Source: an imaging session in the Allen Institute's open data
# Deep visual cortex in an idle mouse: a few cells fire when the eye shuts, while picture-driven cells barely mark a change

The mouse in this session watched an hour of flashing photographs. Eight neurons deep in its primary visual cortex responded far more strongly to something outside the experiment: the closing of its own eye. They lay on one side of the imaged area, and most of them fired again when the screen apparently went dark at the very end.

The event the experiment was built around, a switch from one photograph to another, had surprisingly little effect on the neurons that carried those photographs. The surrounding mesh of axons and dendrites responded half as much again to a new picture, but the cell bodies responded about equally to its first showing and its tenth. At this depth, in this mouse, the cells mostly reported what was in front of the eye, with a strength that followed running and arousal.

## The circuit and the experiment

Primary visual cortex receives the retina's signals through the thalamus. Its deep excitatory neurons combine that input with signals from the layers above and pass the result to other cortical areas and to subcortical targets. Here 183 excitatory cells were imaged 375 µm below the surface, a depth the Allen Institute assigns to layer 5 (Millman et al., 2020, eLife). Some of the faintest may be dendrites or cells just out of focus. The field measured about 350 by 400 µm and was sampled 31 times a second.

The cells made the calcium indicator GCaMP6f, which brightens when a neuron fires. Responses below are percentage rises in brightness. The fine processes between cell bodies, called neuropil, glow too, and give a pooled measure of many excitatory neurons near and far. Their light spills heavily into the cell bodies at this depth, so the numbers for cells exclude that share unless stated. Any weak firing in step with the neuropil is lost along with it.

The mouse, a four-month-old male, had been trained to lick for water when a repeating picture changed. On this day the spout was withdrawn. The eight photographs were not those used in training, and had been seen in three earlier sessions. Each flash lasted 250 ms and was followed by 500 ms of grey. The picture changed 349 times, and 198 flashes were omitted. Five minutes of grey screen came before and after, and ten showings of a 30-second film ended the session. The mouse sat still for 78% of the flashes and ran for 16%.

## Eight cells fire when the eye closes

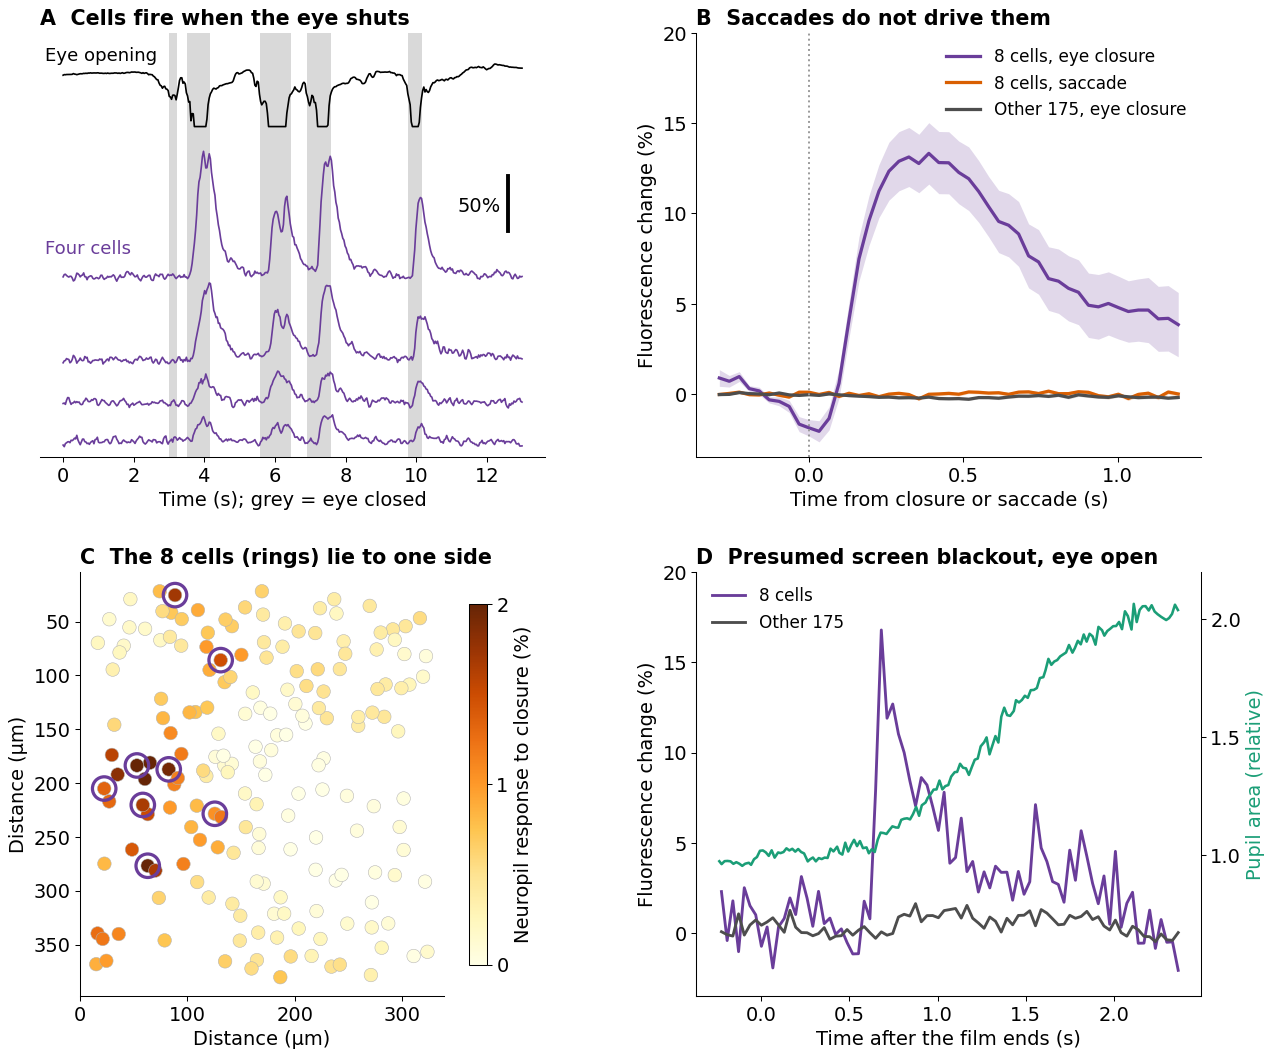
The tracked eye closed to less than half its usual opening 66 times, in 28 bouts, for about half a second on average. Many closures came about a second apart while the mouse fidgeted, so some may have been a grooming paw covering the eye.

Eight cells (4%) responded well beyond anything seen at randomly shifted times (panels A and B). Their average rise was 11%, against 1.7% for each cell's most effective photograph. The strongest averaged 32% and sometimes doubled in brightness. The group reached half its peak about 140 ms after the eye closed, and responded to two closures in three, chiefly those that hid the pupil. The other 175 cells, taken together, did not brighten.

Other movements did not drive them. With the eye open, the group showed no average rise at 308 rapid eye movements, 69 starts of running, or 316 sideways shifts of the brain as large as those during closures. Nor did it need a picture to interrupt: four closures in front of the plain grey screen gave rises of 8 to 17%, although three very brief ones gave none. The eight are also not fragments of the strongest cell. When one scene of the film doubled that cell's brightness, the other seven barely moved.

The end of the session supplied an accidental test (panel D). About 0.6 s after the film stopped, the pupil began to widen, doubling in area within two seconds while the eye stayed open. The screen had very probably gone dark, although its brightness was not logged. At that moment the eight cells rose by 12% and the rest by 0.3% on average. Seven of the eight were among the 19 most strongly activated cells in the field, alongside several that ignored closures. It is a single event, but it points to darkening as the trigger, more than to a command to blink or a touch on the face.

The group also burst together a few other times with the eye open, twice at least as strongly as at the blackout. Nine of the 14 largest such bursts came just after one particular photograph vanished. That would fit if its removal darkened their part of the visual field.

All eight cells lay in a strip holding 36% of the population (panel C). Neuropil in that strip responded to closure at least three times as strongly as neuropil elsewhere, partly because of the eight cells' own processes. Whether they form a true cluster is less clear. They averaged 111 µm apart, against 171 µm for random sets of eight (p = 0.01). But part of the field was dim, and sets drawn from equally bright tissue averaged 134 µm (p = 0.13).

Other work shows that mouse visual cortex contains patches dominated by responses to light or to dark, the dark patches being roughly 100 µm across (Tring, Duan and Ringach, 2022, Nature Communications). In people, early visual cortex treats a blink much like a blank gap in the display, although there activity drops and then rebounds (Golan et al., 2016, eLife). My guess is that these cells are fed by the retinal pathway that signals dimming. They could belong to a dark-preferring patch, but the blackout raised the neuropil equally inside and outside their strip (3.5% and 3.3%), which argues against one. No light and dark spots were shown to settle it.

## A new picture boosts the neuropil but hardly the cells that encode it

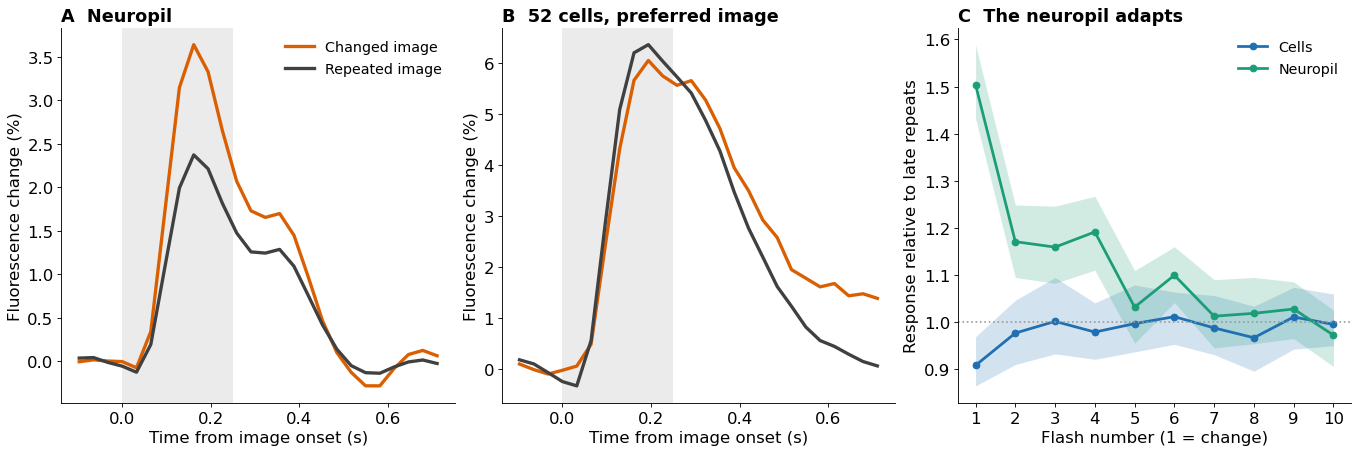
The neuropil behaved as visual cortex is expected to. It rose by 2.7% for a changed picture and 1.8% for late repeats of the same picture, a ratio of 1.49 (panel A). The advantage held for all eight pictures, and was the same whether the mouse ran or rested. Two-thirds of it was gone by the second flash (panel C). The pupil did not react to changes, so a jolt of arousal is an unlikely cause.

The 52 cells with clear picture responses did not follow. They rose by 4.9% when their preferred picture first appeared and 5.4% on its late repeats, a ratio of 0.91. The late gap between the curves in panel B arises because repeats ride on the fading signal of the previous flash. That leftover calcium could also make the indicator more responsive and hide some adaptation.

The exact ratio depends on how the cells are measured. For cells picked equally on changes and repeats and tested on other trials, it was 1.00. With no neuropil removed it was 1.06. The strongest contrary evidence comes from the Institute's estimates of firing events, which retain most of the neuropil signal and give 1.26. Averaged over all cells and pictures, the Institute's lightly corrected fluorescence gives 1.43, close to the neuropil's own value. So the well-driven cells adapt much less than their surroundings, but there is no firm sign that repetition strengthens them.

These cells were not at their ceiling. After an omitted flash, the same picture drew 6.5% from them, clearly more than it drew as a change. A longer pause helped them where a different preceding picture did not.

The neuropil's adaptation probably reflects fatigue in pathways specific to each picture, perhaps including axons descending from the upper layers. Why the cell bodies largely escape it is open. One possibility is that a new picture recruits extra inhibition along with extra excitation, and that the two fade together. Another is that the adapting signal belongs to many weakly active cells whose contribution cannot be separated from neuropil. The absence of reward may also matter, but one passive session cannot test that.

## Each picture has a few cells for its arrival and others for its departure

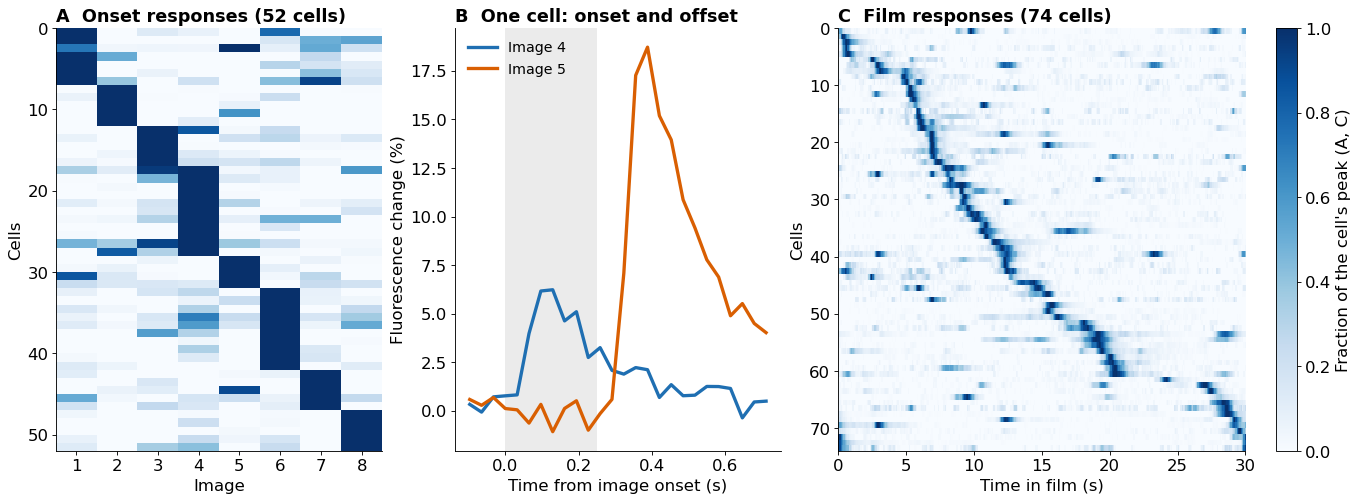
Those 52 cells, 28% of the population, rose reliably by more than 2% at the onset of at least one picture. Lowering the bar to 1% admits 83 cells, and leaving most of the neuropil's light in admits about 140. The 52 reached half their peak at a median of 106 ms. Forty of them responded to only one picture, and each picture recruited 5 to 14 cells (panel A). The second-best picture typically drew about a quarter of the best response, and 47 cells kept the same favourite from the first half hour to the second.

Eleven cells (6%) fired when a picture disappeared, reaching half their peak about 80 ms after the return to grey. Most were selective, although one responded to the end of all eight pictures. Four cells responded to the arrival of one picture and the departure of another (panel B).

This is what a receptive field with light and dark subregions would produce. Removing a picture of the wrong contrast gives the same local change as showing one of the right contrast. The separation is not a strict rule, however. Two cells gave brief, small responses to both the arrival and the departure of the same picture, and with responses this sparse, chance alone predicts only one or two such overlaps.

## The film wakes cells that the photographs leave quiet

Many cells that ignored the photographs were not simply unresponsive. During the film, 74 cells (40%) had a repeatable peak above 10%, and 14 exceeded 50%. Each was typically active for about a second of the 30, and their peaks were scattered through most of the film (panel C above). Only 13 cells reached a 10% peak for any photograph.

The mouse was more aroused during the film, which explains little of the gap. Among flashes seen with a similarly wide pupil, 22 cells passed 10% and none passed 50%. Of the 74 film cells, 49 had no clear onset or offset response to any photograph, so the film recruited about two in five of the cells that the photographs missed. A cell's peak for the photographs said almost nothing about its peak for the film (rank correlation about 0.1).

The film offers motion, many more patterns, and longer drive during which calcium can accumulate. Any of these could contribute. Eight random quarter-second moments of the film caught only about 35 cells above 10%, so variety accounts for much of the gap. The likely lesson is that these cells have narrow requirements, which eight brief stills rarely meet.

## Running nearly doubles the response, but the picture stays readable at rest

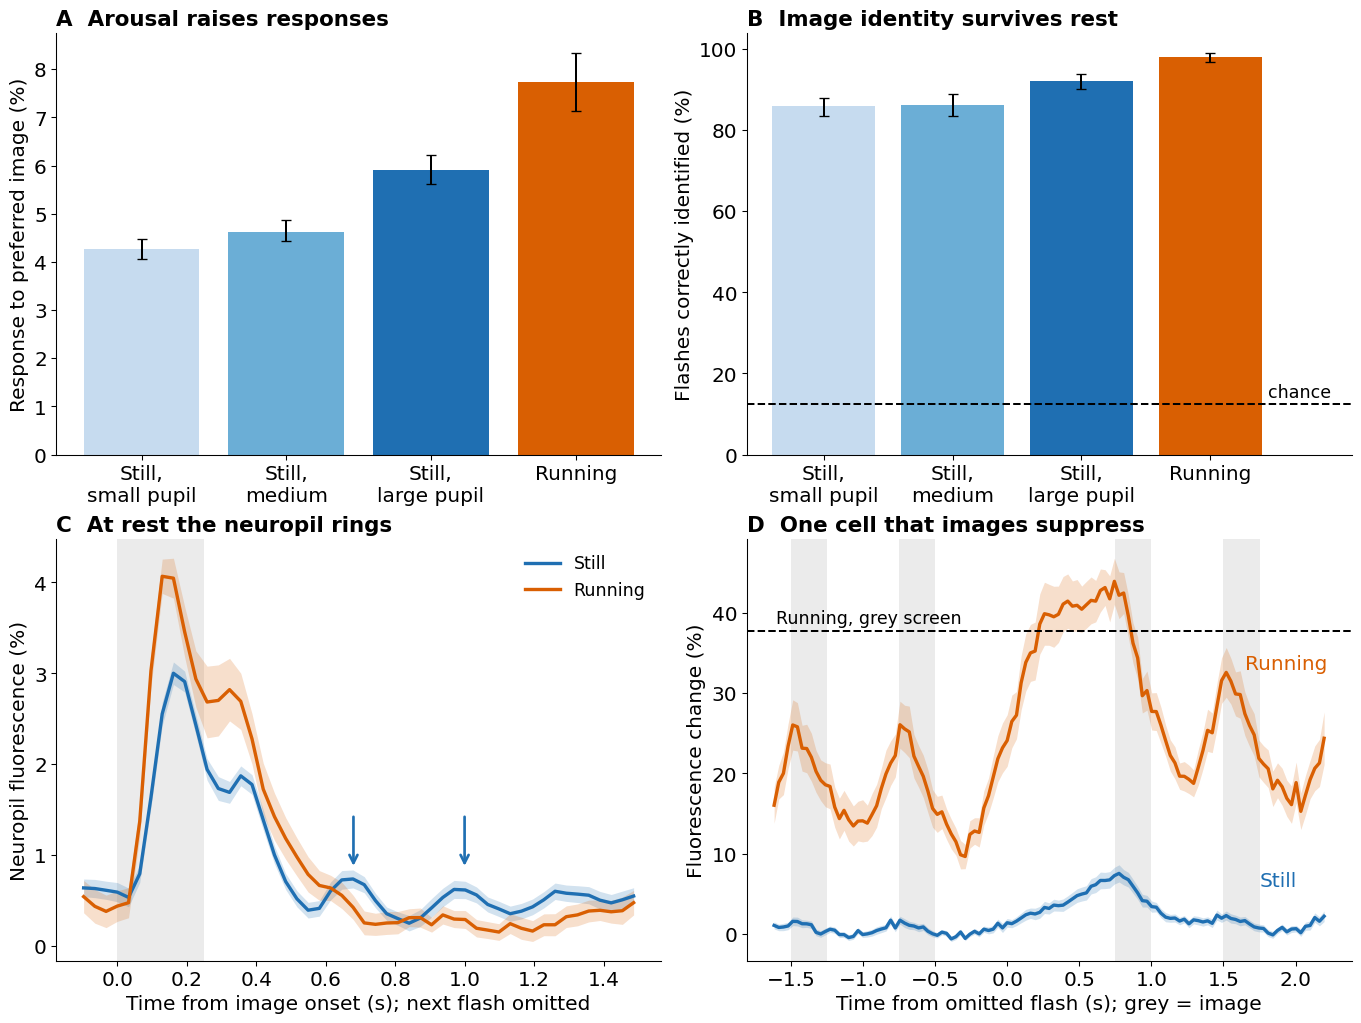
Responses to the preferred picture averaged 4.3% when the mouse was still with a small pupil, 5.9% when it was still with a large pupil, and 7.7% when it ran (panel A). That is a 1.8-fold range, and 44 of the 52 cells were stronger in running than in the quietest state. The effect appeared early, midway and late in the hour, so slow drift does not account for it. A wide pupil signals arousal but also admits more light, and the two cannot be separated here.

Gaze mattered too. In 14 cells, eye position explained a further 5% or more of the variation between flashes, as expected when a picture slides across a receptive field. But with horizontal gaze held to a narrow central range, responses still rose from 4.2% to 7.9%.

Even the quietest state preserved the message. The population's response to a single flash identified the picture 86% of the time with a small pupil and 98% during running, on trials set aside for testing (panel B). Chance was 12.5%.

Stronger, more readable responses during running are well known in this area (Christensen and Pillow, 2022, Nature Communications). Part of the gain is already present in the thalamus (Aydın et al., 2018, Nature Communications). Here the neuropil response grew 1.6-fold, so the cells probably share in a broad increase in drive. Running moved cells and neuropil together, whereas repetition pulled them apart.

## The rare response to a missing flash looks like release from suppression

Omitted flashes did not excite the population. Only two cells rose reliably, one of them strongly. About seven cells (4%), including these two, were measurably suppressed by flashes, most only slightly.

The strong cell shows how such a response can arise (panel D above). While the mouse ran in front of the grey screen, it stayed about 38% above its resting brightness. All eight pictures suppressed it about equally, and it began to recover some 200 ms after each one disappeared. During running it therefore averaged 19% under the flashes, and the continuous film silenced it. When a flash was omitted, it climbed to 42% and levelled off, close to its ordinary grey-screen level. The match is only rough, since that plateau fell from 48% early in the hour to 26% late. With the mouse still, it reached only 6%.

This cell needs no expectation of the next flash. A steady drive linked to running, interrupted by inhibition whenever there is a pattern on the screen, could produce this time course. Similar ramps are common in VIP inhibitory neurons viewing familiar pictures and rare in excitatory cells of the upper layers (Garrett et al., 2020, eLife). They were rare in this deep population too.

## At rest the neuropil rings and carries slow waves, while the picture cells fall quiet

When the mouse was still, the neuropil did not simply settle after a flash. Omissions left a gap long enough to show it ringing (panel C above). The offset peak at 0.36 s was followed by smaller peaks at 0.68 and 1.00 s, a rhythm of about 3 Hz. These echoes measured 0.4% and 0.3% across 144 flashes, and were not seen in the 31 comparable flashes during running. The second falls roughly where a response to the omitted picture would, but its spacing suggests a continuing echo of the previous one.

Familiar stimuli are known to evoke a somewhat faster rhythm, near 5 Hz, in mouse visual cortex (Gao, Lim and Chubykin, 2021, Journal of Neuroscience). The ringing here may be a relative, produced by inhibition and rebound within cortex or between cortex and thalamus. This session ties it to stillness and cannot say whether familiarity contributes.

With no pictures at all, the resting neuropil rose and fell in slow waves whose crests could match a flash response. Fluctuations at 0.5 to 2 Hz were three times larger in the final, motionless grey period than during running in the first, an hour earlier. Within the final period they grew as the pupil narrowed (rank correlation −0.61). During running on grey, activity was instead concentrated in a few cells: three of them, including the suppressed cell above, produced 52% of all large calcium transients.

The groups that pictures had driven together did not visibly reassemble. Cells sharing a favourite picture had a mean correlation of 0.22 during the flashes, as their common preference would predict. On the grey screen it was 0.004 before the hour and 0.003 after it, about the same as for cells with different favourites. A trace of extra correlation, about 0.01, appeared afterwards only when less neuropil was removed. The eight eye-closure cells were also nearly independent on grey while the eye stayed open (0.03 or less).

This is a weak test of replay, because the typical picture cell produced at most one or two clear transients in five minutes of grey, and single spikes are easily missed at this depth. As far as this one plane in one mouse shows, these cells depend on the screen for nearly all their strong firing, and fall almost silent when it is blank.

